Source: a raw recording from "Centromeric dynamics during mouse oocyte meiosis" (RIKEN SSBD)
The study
Confocal time-lapses of mouse oocytes in meiosis, on SUMO, PIAS ligases, Sgo2 and PP2A at centromeres, and on centromeric cohesion.

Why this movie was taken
It is one of several recordings of oocytes expressing mEGFP-Rec8f-mCherry-CENP-C, two tags at kinetochores joined by what is, by its name, a cleavable Rec8 fragment. A parallel set uses a fragment named non-cleavable (nc). By the design, comparing the two tags should report whether the linker is intact, but this is inferred from the name. Left: fluorescence, a maximum projection of 5 planes 3.9 µm apart; green is mEGFP and magenta mCherry (probable assignment, as the archive's colour key seems copied from another set), and overlap looks white. Right: transmitted light, middle plane. 165 frames, about 2.03 min apart, 0 to 332.7 min; the meiotic stage at the start is not recorded. Field 35 µm, 0.138 µm per pixel. Images are smoothed, gamma 0.8, with fixed contrast per channel; bleaching is uncorrected, and a weak channel can show mostly background. Whole-field jumps are probably re-centring by the microscope. Depth is lost in the projection.

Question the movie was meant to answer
Do the green and magenta signals at kinetochores change relative to each other during meiosis, and if so when and where?

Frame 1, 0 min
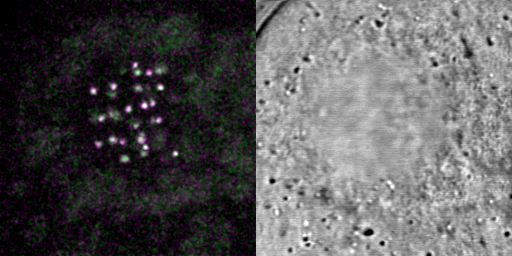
This mouse oocyte appears to be in meiosis I, with its chromosomes gathered but not separated and the separase sensor apparently still intact. At this stage, 20 bivalents normally present 40 sister-kinetochore pairs, each pair usually acting as one unit. Cohesin containing Rec8 holds the chromosomes together. In mouse oocytes, the anaphase-promoting complex destroys securin and cyclin B1 at anaphase I, freeing separase to cut Rec8 along the arms, while Sgo2-PP2A keeps centromeric Rec8 dephosphorylated and resistant.

The sensor puts that protease reaction at the kinetochore: CENP-C should anchor mCherry there, while mEGFP is held only through the Rec8 fragment. Cleavage should therefore release mEGFP and leave mCherry, whereas bleaching or focus could also change the ratio.

Now, roughly two dozen resolvable kinetochore foci, most carrying both tags, spread over about 11 by 13 µm, with no single plate or two separated sets. They lie within an organelle-poor zone that shows no sharp nuclear envelope or nucleolus, so the nucleus has probably broken down and a spindle is probably assembling, making prometaphase I likely. Some foci look relatively richer in mEGFP, but these are often dim or blurred, so depth and unequal signal may explain them. Overlapping or out-of-plane kinetochores probably account for the low count.

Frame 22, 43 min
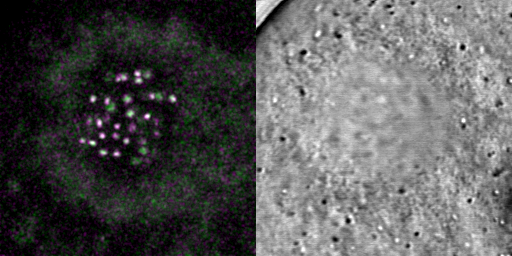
The oocyte still holds its bivalents together while microtubules probably keep pulling and reorienting them, and the sensor gives no sign that separase has become active. Kinetochores shift relative to one another, yet their cloud stays about 12 to 13 µm across and neither tightens into a plate nor splits into two sets. Between 14 and 28 min they fall into loose rows, possibly bivalents stretched along a shared spindle axis, but this order is weaker by 43 min, so biorientation is probably incomplete or the spindle has turned.

Most sharp kinetochores keep both tags. Foci richer in mEGFP, commoner at 14–20 min, come and go and tend to be blurred, which fits changing focus; cleavage should instead cause a lasting mEGFP loss.

A diffuse ring around the organelle-poor zone becomes clearer, probably as cytoplasm and organelles crowd around the spindle. It appears in both channels, so it is not evidence of released mEGFP.

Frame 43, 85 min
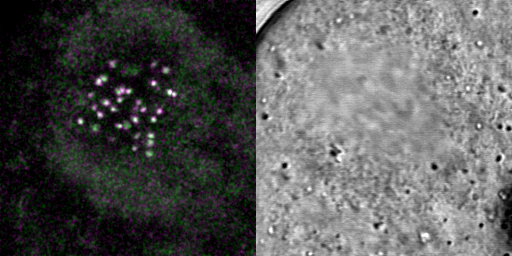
The oocyte remains in a prometaphase-like state: its bivalents are probably still being pulled and reoriented, and it shows no sign of separase activity. About 30 kinetochores are now resolvable, still spread over roughly 12 to 13 µm, with neither a plate nor two separating sets. Many keep their relative places from 57 to 71 min, including a short file at one edge that persists to 85 min. The central kinetochores look rearranged by 85 min, so some bivalents have probably shifted, or the whole array has tilted; the projection cannot separate these.

Sharp kinetochores still carry both tags. The dim, mixed pattern at 77 min recovers by 85 min, as focus would explain and lasting cleavage would not. With the linker apparently intact, this long period serves as the baseline before any anaphase.

The organelle-poor zone looks somewhat more oblique at 65 and 85 min, possibly around an elongating spindle, but its edge varies too much to establish an axis.

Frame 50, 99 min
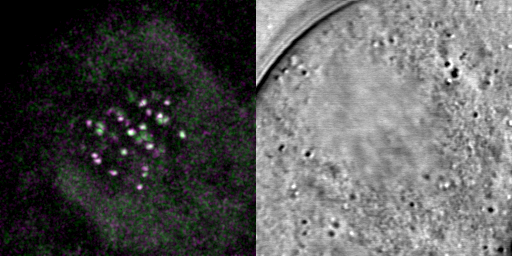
The oocyte stays in a prometaphase-like state, with bivalents apparently still being moved and reoriented by spindle forces and no sign of separase activation. The kinetochores rearrange within a cloud still roughly 12 to 13 µm across. The file at one edge is clear at 89 min, bends and loosens by 93 min, but three kinetochores again sit in line there at 97–99 min. Its members probably shift or tilt while staying neighbours, as bivalents held in a common spindle would. Fewer, about two dozen, are clearly resolvable at 99 min, probably through overlap or focus.

The organelle-poor zone now looks oblong more consistently, with diffuse bands flanking its long sides and its axis running from the nearby cortex toward the cell interior. This fits an elongating bipolar spindle, although no microtubule marker confirms it. The chromosomes end about 19 to 20 µm from the cortex, at most 1 µm or so closer than at 85 min, so their apparent displacement is largely a shift of the field, with little spindle migration as yet.

Kinetochores richer in mEGFP vary between frames, and most sharp ones keep both tags. With no lasting mEGFP loss, the Rec8 linker still appears intact.

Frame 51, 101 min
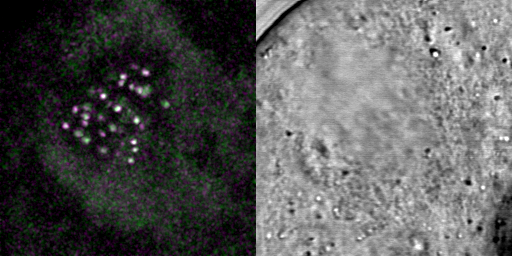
The oocyte's spindle is still holding its bivalents in a prometaphase-like array, and no anaphase has begun. The cortex, organelles and kinetochores shift together, so most of this movement is the field being re-centred. With that removed, many sharp kinetochores keep their neighbours, including the short file on the interior side. The array seems to have turned by only a few degrees, possibly as the spindle pivots or tilts; two minutes is too short to establish a trend. This coherence suggests that chromosomes share a mechanical frame, presumably spindle microtubules, with smaller individual adjustments within it.

About 30 kinetochores are resolvable again, including dim ones near the cortex, supporting overlap or focus as the reason for the low count at 99 min. Sharp kinetochores still carry both mEGFP and mCherry, and those richer in mEGFP remain mostly blurred. The Rec8 linker therefore appears intact, with separase probably still inhibited.

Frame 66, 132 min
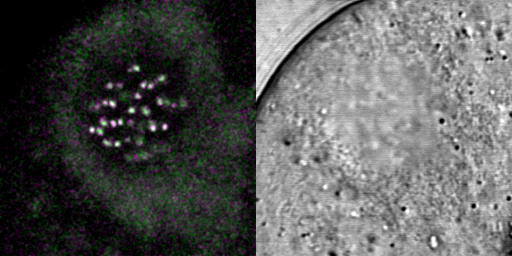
The oocyte's chromosomes come closer to the cortex during this half hour, while the kinetochores fall into better order and anaphase has not begun. The centre of the array lies about 19 µm from the nearest visible cortex at 101 min and about 15.5 µm by 132 min, although the array itself hardly changes size. Re-centring cannot produce that, because it moves cortex and chromosomes together. The spindle is probably migrating toward the surface, as mouse spindles do late in meiosis I by actin-driven transport (PMC11095938), although a change of focal plane or a roll of the cell could contribute.

Kinetochores keep rearranging until about 112 min. Many then hold their relative places to 122 min, and by 132 min they lie in roughly parallel rows and short pairs. Rows would fit bivalents stretched along a shared axis, although similar order faded once before. The array is still about 12–13 µm across, without a metaphase plate.

The organelle-poor zone now looks rounder, and its diffuse rim is nearly continuous. This weakens my earlier inference of a spindle axis running from the cortex inward.

At 105 min, several kinetochores look richer in mCherry, as cleavage would predict, but the imbalance does not last. By 132 min most sharp kinetochores carry both tags, so the Rec8 linker appears intact.

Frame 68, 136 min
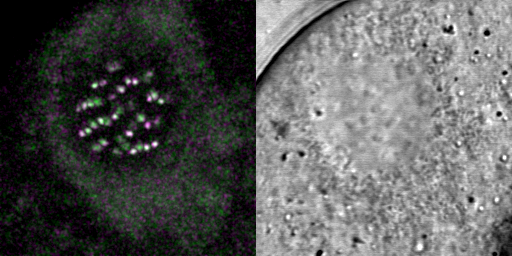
The oocyte's spindle probably still holds the bivalents in late prometaphase I, with their alignment improving but no anaphase. The kinetochores keep the row-like order seen at 132 min and sharpen it by 136 min into several nearly parallel files, some tilted further than before. That persistence makes chance overlap less likely, though without knowing which kinetochores belong to one bivalent, I cannot say whether the files run along the spindle axis or across it. The array remains about 12 µm across, without a single plate or separating halves.

Kinetochores on the interior side become sharp by 134 min, while those nearest the cortex have dimmed by 136 min. The array has probably tilted, or the focal plane has moved, as changing organelles also suggest.

By 136 min, one or two kinetochores look richer in mCherry while others look richer in mEGFP. Such scattered imbalance does not suggest separase acting throughout the array, so the Rec8 linker still appears largely intact.

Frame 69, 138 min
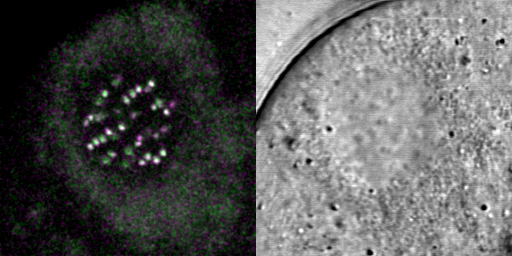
The oocyte's spindle still carries the bivalents as a connected array, probably in late prometaphase I, with small individual movements inside it and no anaphase. Cortex, organelles and kinetochores mostly shift together as the field is re-centred. Allowing for that, two long files persist, while kinetochores on the side farthest from them now line up into a clearer third file. A pair near the cortex seems to have pivoted, though a tilt in depth could look the same.

The files have turned by at most a few degrees and now run roughly parallel to the nearby cortex. If bivalents are stretched along them, the spindle would lie in that direction too, but the files could also run across its axis. The array stays about 12 µm wide.

Most sharp kinetochores keep both tags. A few look richer in mCherry, but I cannot match them confidently to those at 136 min, so they do not yet indicate lasting mEGFP loss or active separase.

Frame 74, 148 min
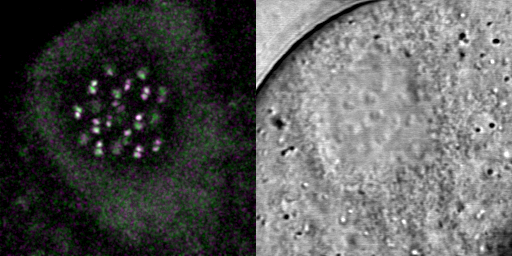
The oocyte probably now holds its bivalents in a spindle viewed close to pole-on, still before anaphase. The long files give way between 138 and 140 min to close kinetochore pairs about 1 µm apart, and the pairs share one lean. Between 138 and 148 min that shared direction swings by roughly 35–50°, while the layout of the array itself hardly rotates. A near-end-on spindle whose small tilt changes direction would do this: homologous kinetochores lie mainly above one another, and every bivalent shows the same slight offset. The files were then probably neighbouring pairs lined up end to end when the offset pointed along the rows.

By 148 min the kinetochores make roughly 20 clusters, close to the number of bivalents, over about 12 µm. The rounded organelle-poor zone and small ring-like profiles, probably chromosomes, also fit. A missing narrow plate therefore does not show poor alignment. Partly resolved sisters remain possible, and movement between optical planes could double some kinetochores with one common offset too.

Within some pairs, one focus looks richer in mEGFP and its partner in mCherry, but both tags persist overall, so there is no clear sign of separase cutting the linker.

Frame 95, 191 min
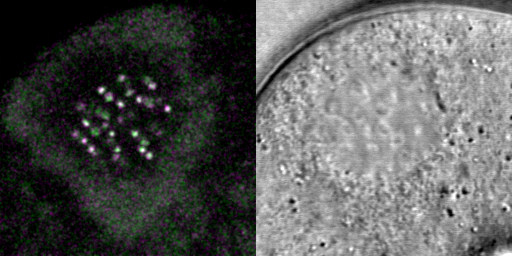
The oocyte probably still holds its bivalents bioriented in a spindle seen near pole-on, and the direction of that spindle's tilt now turns steadily, without anaphase. Through 162 min most kinetochore pairs share nearly one orientation. From about 166 min that shared direction turns the same way in step across the array, and by 176–191 min the pairs lie roughly 30–45° from where they were, while the nearby cortex keeps nearly the same orientation and stays about 14 to 15 µm away. Pairs also look somewhat wider, typically about 1.1–1.2 µm apart before and 1.2–1.4 µm by 183–191 min, and the ring-like chromosome profiles give way to short bars. Both fit bivalents viewed less end-on, though stronger stretching could contribute.

This coordinated turn strengthens the pole-on reading, because sister kinetochores resolved on separate chromosomes need not all point the same way. A shift of the cell between optical planes would also be shared, but would have to change direction just as smoothly. Pairing is harder to assign by 191 min, when some kinetochores form short files.

The array stays 11–13 µm across, and most sharp kinetochores keep both tags. The Rec8 linker thus appears intact, with separase probably still inhibited.

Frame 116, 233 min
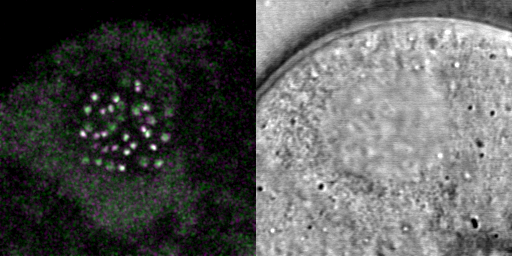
The oocyte probably remains before anaphase in meiosis I, its bivalents still sharing a tilt that keeps turning. The kinetochore pairs do not simply lose their slant after 211 min: their common direction turns by a further 25–35° between 191 and about 221 min, continuing the earlier swing, while the pairs spread from about 1.4 to 1.5 µm. The agreement between them weakens on the way and is lost only around 233 min. A spindle tipping further from pole-on would lengthen the projected pairs and mix neighbouring bivalents, so the order becomes harder to see; individual adjustments could add to this.

A row then sharpens along the interior edge at 227 min and persists at 233 min, while a short row nearest the cortex becomes a close pair pointing toward it. A focal shift could contribute: the cortex also changes appearance, and its nearest stretch now lies in a somewhat different direction.

About 35 kinetochores are now resolvable, close to the 40 expected if sister pairs act as units. They still span roughly 12 µm, without two receding sets. Foci richer in either tag remain scattered, but most sharp kinetochores carry both, so the Rec8 linker appears largely intact and separase probably still restrained.

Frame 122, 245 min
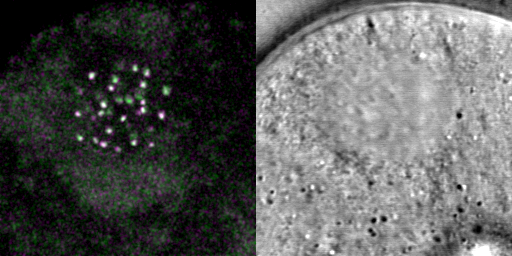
The oocyte's bivalents probably remain held in the spindle before anaphase, and most of the apparent rearrangement here is probably a change in the depth sampled. At 235–237 min the kinetochores form a smaller, partly different pattern, yet by 239–241 min the interior row and much of the 233 min arrangement return. Real reshuffling would be unlikely to reverse so neatly. The pattern shifts again at 243 and 245 min, when fewer than 30 kinetochores are clear and the interior row is shorter and looser. An abrupt rearrangement over one or two frames is therefore weak evidence of chromosome movement by itself, unlike the slow, shared turn of the kinetochore pairs seen earlier. That shared direction is now lost.

Ring-like profiles reappear in the organelle-poor zone at 237–241 min, modestly favouring bivalents seen end-on. In that view, early separation along depth could be missed. However, most sharp kinetochores still carry both tags at 245 min, and the scattered imbalances do not last, so the Rec8 linker appears largely intact and gives no sign of active separase.

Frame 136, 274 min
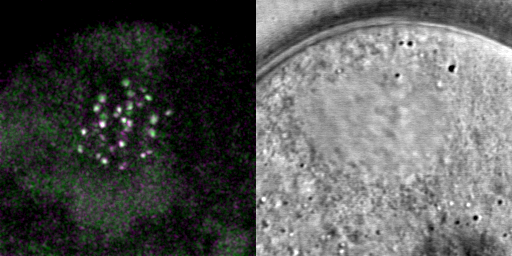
The oocyte probably still holds its bivalents in a pre-anaphase spindle, with small movements of individual bivalents and changes in sampled depth both altering the kinetochore pattern. Some landmarks, including the kinetochore nearest the cortex, persist from about 256 to 264 min, but the pattern differs at 270 and again at 274 min. The array stays roughly 12 µm across and about as far from the cortex, so the inward shift at 274 min is not spindle migration.

By 274 min, kinetochores toward the cortex look richer in mEGFP and often broader, while several toward the interior look richer in mCherry. A tilted array, with the two channels focused at slightly different depths, could produce this gradient; local linker cleavage is possible but less likely, because both tags remain on most sharp kinetochores and mCherry-rich ones were also scattered earlier. With no lasting, array-wide mEGFP loss, separase is probably still inhibited. Mouse oocytes commonly spend hours in prometaphase I, so this long wait alone does not indicate arrest.

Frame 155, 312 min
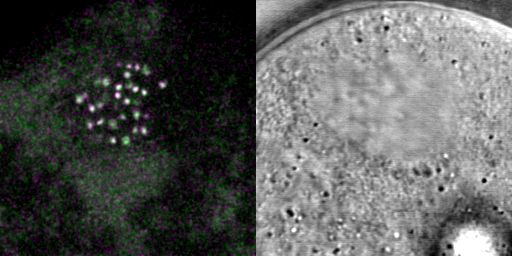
The oocyte probably still holds its bivalents in a pre-anaphase spindle, with no sign that separase has switched on. From 274 to 280 min the kinetochore pattern changes sharply, but between 286 and 306 min it is steadier. An outlying kinetochore on the flank, seen in nearly every frame from about 282 min, keeps a similar place 6 to 7 µm from the middle of the array, and a short row or pair lies just interior to it. This suggests bivalents held by stable attachments with smaller local adjustments. By 312 min the outlier remains, but the row is harder to identify. The array stays about 10–12 µm across and moves with the cortex, so its shift at 312 min is re-centring, not spindle migration.

The cortex-to-interior gradient in tag ratio seen at 274 min has already gone by 276 min. Kinetochores richer in either tag are scattered afterwards, and most sharp ones carry both at 312 min. Recovery within two minutes argues strongly against local cleavage, which should be irreversible at a given kinetochore unless new sensor replaced the cut one, and favours tilt or focus.

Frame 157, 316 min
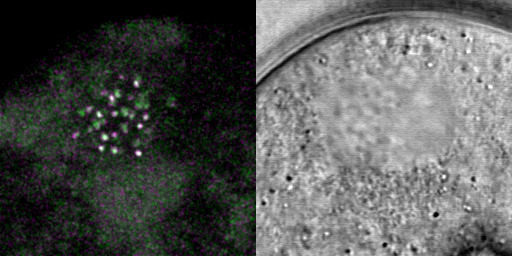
The oocyte probably still holds its bivalents in a pre-anaphase spindle, with mainly the sampled depth changing over these four minutes. The cortex and kinetochores move together, so the overall shift is re-centring, but the cortical outline and surrounding organelles also change, and chromosome profiles that looked like bars at 314 min appear rounder at 316 min. Some spindle tilt could contribute. About 30 kinetochores still span 10–11 µm, excluding the outlier, without two receding sets.

The outlying kinetochore is informative because its isolation makes it traceable. It is sharp with both tags at 312 and 314 min, then dim, blurred and richer in mEGFP at 316 min, like several kinetochores on that side of the array. Cleavage would remove mEGFP and spare mCherry, so this change runs the wrong way and supports different focus in the two channels. A few kinetochores look richer in mCherry, but they are scattered and many sharp ones keep both tags. Separase is probably still inhibited.

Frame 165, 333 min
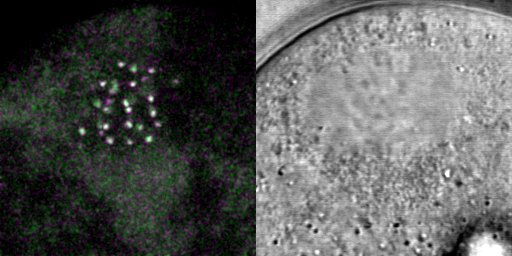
The oocyte probably still holds its bivalents in a pre-anaphase spindle as the recording ends, so this movie supplies the uncleaved baseline rather than the separase reaction itself. Kinetochores keep changing their pattern: two short files look clear at 331 min and survive only partly at 333 min. About 25 kinetochores then span 10–11 µm, roughly as far from the cortex as before, without two receding sets. Rounded and bar-like chromosome profiles also remain within the organelle-poor zone.

The outlying kinetochore supports my focus explanation. It regains both tags at 318 min, dims at 323 min, brightens again at 325–327 min, then fades. Reversible changes in depth explain this better than cleavage.

Most sharp kinetochores still carry mEGFP and mCherry, so the Rec8 linker appears largely intact, probably because securin and cyclin B1 still restrain separase. This oocyte cannot show whether the linker is cut at anaphase, or distinguish ordinary timing from delay.

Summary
CENP-C anchors mCherry at kinetochores, and the Rec8 fragment tethers mEGFP to it, so separase should strip mEGFP and leave mCherry. Before anaphase, securin and cyclin B1 normally restrain separase. This oocyte probably stays in that state throughout. Its kinetochores occupy an organelle-poor zone with no visible nuclear envelope and rearrange within a cloud about 10–13 µm wide until 333 min, without separating into two sets. The array comes nearer the cortex, from about 20–21 µm at 0–45 min to about 14–15 µm by 160 min, mostly between 85 and 145 min, which fits spindle migration, though focus or rolling of the cell could contribute. From 132 min neighbouring kinetochores share one direction. It turns steadily, by about 80° between 148 and 221 min, while the array itself hardly rotates, and is lost by 233 min. A spindle seen near pole-on, with a slowly turning tilt, fits this. Patterns that revert at 235–241 min show that sampled depth explains some other apparent movement, since the planes are 3.9 µm apart. Meiosis I is likely: a sibling oocyte filmed the same day starts with a similar array, separates two sets and then forms what looks like a polar body. The exact stage, prometaphase or metaphase, stays provisional.

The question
Partly. In this oocyte the balance shows no lasting, array-wide loss of mEGFP: the typical mEGFP:mCherry ratio stays within about 15% of equality when averaged over half-hour blocks and, if anything, rises slightly. At single kinetochores it varies with sharpness. Blurred foci look richer in mEGFP and sharp ones slightly richer in mCherry, as a focus difference between channels would give. A gradient across the array at 274 min is gone two minutes later, and the outlying kinetochore turns mEGFP-rich at 316 min and regains both tags at 318 min. The linker therefore looks largely intact, although partial cleavage could be missed. No anaphase is visible here, but the sibling shows what cleavage looks like: from about 65 min, as its two sets part, the ratio falls from roughly equal to below 0.4 by 80 min, with mCherry remaining at the kinetochores. So this sensor can lose mEGFP at anaphase, and the present movie supplies the stable pre-anaphase baseline.

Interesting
1. Kinetochores pair about 1 µm apart at 142–170 min and their shared direction turns together. They are probably homologous kinetochores seen nearly end-on. Doubling by movement between planes would also give a common offset, but would have to turn equally smoothly; sisters are less likely. Confidence in the pole-on view is moderate. Finer optical sections with DNA and tubulin labels would decide.

2. One kinetochore stays at or beyond the array's edge from about 282 min, while anaphase remains absent. It might mark a misaligned chromosome, or simply one at the plate's rim. A link to checkpoint delay is speculative: meiosis I in mouse oocytes is thought to tolerate rare misaligned bivalents (PMC3898714), and two other siblings I sampled also showed no separation in the same period. Mad2 imaging and Mps1 inhibition would test it; longer recording would separate delay from arrest.

3. Diffuse signal in both channels rims the organelle-poor zone, clearly at 101 and 148 min, and siblings show it too. Organelles, perhaps ER or mitochondria, may crowd around the spindle; autofluorescence could contribute. The rim is clear, its identity unknown. Organelle markers and uninjected oocytes would test this.

